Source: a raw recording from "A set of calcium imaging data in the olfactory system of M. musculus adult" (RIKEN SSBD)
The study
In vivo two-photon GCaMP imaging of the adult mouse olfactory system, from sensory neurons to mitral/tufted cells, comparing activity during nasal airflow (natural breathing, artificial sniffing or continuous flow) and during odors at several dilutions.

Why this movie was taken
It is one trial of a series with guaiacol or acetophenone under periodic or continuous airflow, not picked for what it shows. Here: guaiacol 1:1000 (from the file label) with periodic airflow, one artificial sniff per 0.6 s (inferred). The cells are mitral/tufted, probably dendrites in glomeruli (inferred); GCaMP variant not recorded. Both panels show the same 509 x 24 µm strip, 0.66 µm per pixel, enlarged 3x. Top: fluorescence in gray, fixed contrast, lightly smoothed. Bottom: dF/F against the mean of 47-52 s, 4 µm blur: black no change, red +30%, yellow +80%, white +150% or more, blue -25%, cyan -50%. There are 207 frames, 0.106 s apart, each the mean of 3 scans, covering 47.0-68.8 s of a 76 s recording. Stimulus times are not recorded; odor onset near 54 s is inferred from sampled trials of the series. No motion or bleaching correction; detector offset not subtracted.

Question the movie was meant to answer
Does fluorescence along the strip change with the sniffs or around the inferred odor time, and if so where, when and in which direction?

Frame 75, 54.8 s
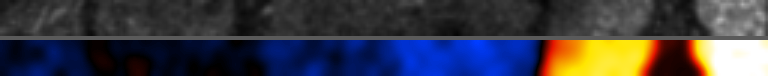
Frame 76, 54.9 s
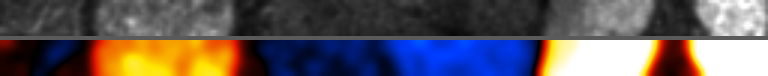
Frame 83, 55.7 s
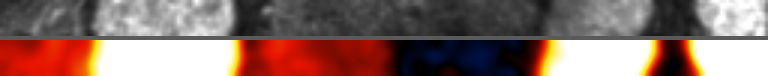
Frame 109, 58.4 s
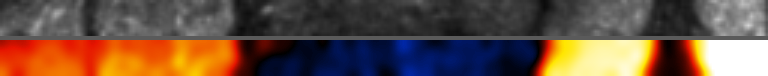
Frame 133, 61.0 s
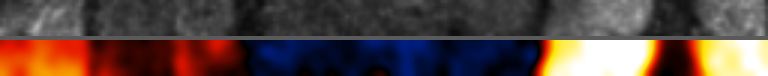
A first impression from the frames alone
Odor blunts and delays the sniff rhythm of an airflow-driven glomerulus, which rebounds when the volleys elsewhere stop. Seen: before 54.8 s this domain swings from about -20% to +16% every 0.6 s. While other glomeruli are driven, the swing falls to about a third, peaks come about 0.1 s late and the mean nears -10%. It peaks at about +11% at 61.2 s, as the third glomerulus falls silent. Troughs become shallower as peaks fall, so this is a change of waveform, not only a lowered baseline. Inference: interglomerular inhibition, or a late guaiacol input partly cancelling the airflow rhythm. The late input alone would not lower the mean. Shared sniff failure is unlikely because other glomeruli keep their volleys.

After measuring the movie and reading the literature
Odor weakens and delays one glomerulus's airflow rhythm
In one olfactory-bulb unit that pulses with each puff of clean air, an odor weakened the pulses over several sniffs and delayed them in all three pulsed-air recordings examined, and the pulses had not recovered by the end of any of them.

What cannot be tested comes first: there are no sensory-terminal movies, no receptor block, no recorded sniff times and no second guaiacol trial with pulsed air. All numbers concern one glomerulus, G4, in what appears to be one field.

Before odor G4 brightens with every artificial sniff, at a fitted amplitude of 14.5 gray units. With guaiacol the amplitude averages 5.8, the peak comes about 0.13 s late, and the mean falls 14%; peaks fall while troughs rise. The airflow-driven neighbour G3 keeps its rhythm, the effect starts at the border between the two, and motion, saturation, repeated frames and frame averaging do not explain it. The same blunting, delay and lower mean occur in 3 of 3 pulsed-air movies, two of them with acetophenone.

Two parts of the first reader's account need narrowing. The shrinkage builds up over sniffs, 11.8 to 4.2, and with acetophenone the first odor cycle is larger than before, only delayed. And the rhythm does not rebound: the mean jumps back when the volleys stop, in 1 of 3 pulsed-air movies, but the amplitude stays at 5-6.5 until the excerpt ends. G1 and G2 also lose their rhythm after odor, so the aftermath is not special to G4.

On cause, the continuous-air movies show two things. Guaiacol excites G4 late in each cycle, almost antiphase to the airflow peak, so the late input that the first reader offered as an alternative exists. And both odors make G4 dip at the first volley, by 3.6 and 6.7 baseline SD, while G3 and G1 do not dip. Adding the late input linearly gives the wrong mean (54.9 against 33.0) and almost no delay, so suppression, occlusion or adaptation must act too. Several measurements speak against simple volley-timed inhibition: the slow build-up, the unsuppressed first acetophenone sniffs, the persistence, inconsistent trough lags, and the absent or marginal offset overshoot under continuous air. I put sensory-neuron inhibition or adaptation (45%) slightly ahead of interglomerular inhibition (35%); PMC8059884 supports the former.

Odor-shifted sniff phase and early inhibition are known (nearest opened paper PMC7378796). The probable source, Iwata 2017, was not read; by its title it is about this very phase shift. The remaining curiosity, a guaiacol response whose mean changes sign with airflow pattern, rests on one trial of each kind, and acetophenone does not show it. This is a clear example of a known kind, with an unlocated cause.

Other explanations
1. Sensory-neuron inhibition, occlusion or adaptation in the same glomerulus. For: progressive build-up, persistence in 3 of 3 periodic movies, guaiacol input to G4 itself in 77, post-odor loss of rhythm in G1 and G2, and PMC8059884 (suppressed M/T calcium often comes with reduced glutamate). Against: rapid onset dips in 2 of 2 continuous movies and the fast jump of the mean at offset in 79. About 45% as main cause, slightly ahead of interglomerular inhibition.
2. Purely linear cancellation by late guaiacol input. Amplitude about right; mean and delay wrong. <5% as sole cause, likely a contributor.
3. Airflow failure. G3 rhythm unchanged. <3%.
4. Motion, bleaching, saturation, neighbour glow. Shift ≤0.1 px; no G4 saturation; glow would brighten, and may hide the dip in the 2 of 8 right-edge sub-regions (inference). <3%.
5. Slow chance drift. A late fall of the mean exists, but blunting repeats at odor time in 3 of 3 periodic movies. <3%.
6. Trial order or adaptation between trials as the reason why 77 and 79 differ: not testable with one trial each.

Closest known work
Nearest opened: PMC7378796 (passages read): sniff-locked M/T cells, odor-evoked phase shifts and early inhalation-linked hyperpolarization in putative tufted cells. Same: odor shifts the sniff phase, inhibition constrains timing. Left as new: simultaneous blunting and delay of an airflow rhythm beside an unaffected neighbour, with the same glomerulus seen under continuous air.
Iwata 2017 (no PMC id, not opened): probable source; may remove what is left.
PMC6597857 (passages read): two-photon, artificial inhalation; inhalation-linked suppression sparse, commoner in studies at 2 Hz. Differs: single inhalations.
PMC8059884 (passages read): M/T suppression often with reduced glutamate; supports rival 1.
PMC11908152 (passages read): interglomerular inhibition in model and M/T glomeruli; not sniff-phase resolved in passages read.
PMC3027679 (passages read): rat M/T, airflow sets rhythm and reshapes odor responses; continuous airflow gives no respiratory rhythm.
PMC13116878 (passages read): discusses airflow-driven glomeruli, citing Iwata.
PMC3610170 (passages read): sniff-timed M/T population responses.

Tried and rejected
- Linear sum of airflow waveform and the 77 guaiacol response: R2 -23.8.
- Regression on unshifted airflow plus 77 trace: R2 0.21, nearly collinear.
- Airflow waveform scaled to 0.36 and delayed 0.12 s: R2 0.81, best description, not a mechanism. Airflow minus G2: 0.68; minus G5 or G6: 0.62.
- 'Immediate' shrinkage, in my first draft: rejected by a check.
- 'Offset overshoot' as general: rejected by a check.
- 'Rebound' as recovery of rhythm: rejected.
- Frame averaging as the cause: each frame averages 3 scans (0.106 s, about 5.6 frames per cycle), the same before and during odor; in a simulation shifting the phase changes fitted amplitude by <1% and timing by <0.003 s. Spatial averaging: 8 of 8 sub-regions agree. Excerpting: only 47-69 s of 76 s is shown, so recovery after 68.8 s and drift before 47 s cannot be judged.
- Display: gray against decoded dF/F r=0.9999; the baseline choice does not enter the gray-based amplitudes. The detector offset is not subtracted, so percentages are approximate.
- The last paper search was refused, so sensory-neuron inhibition papers were not opened.

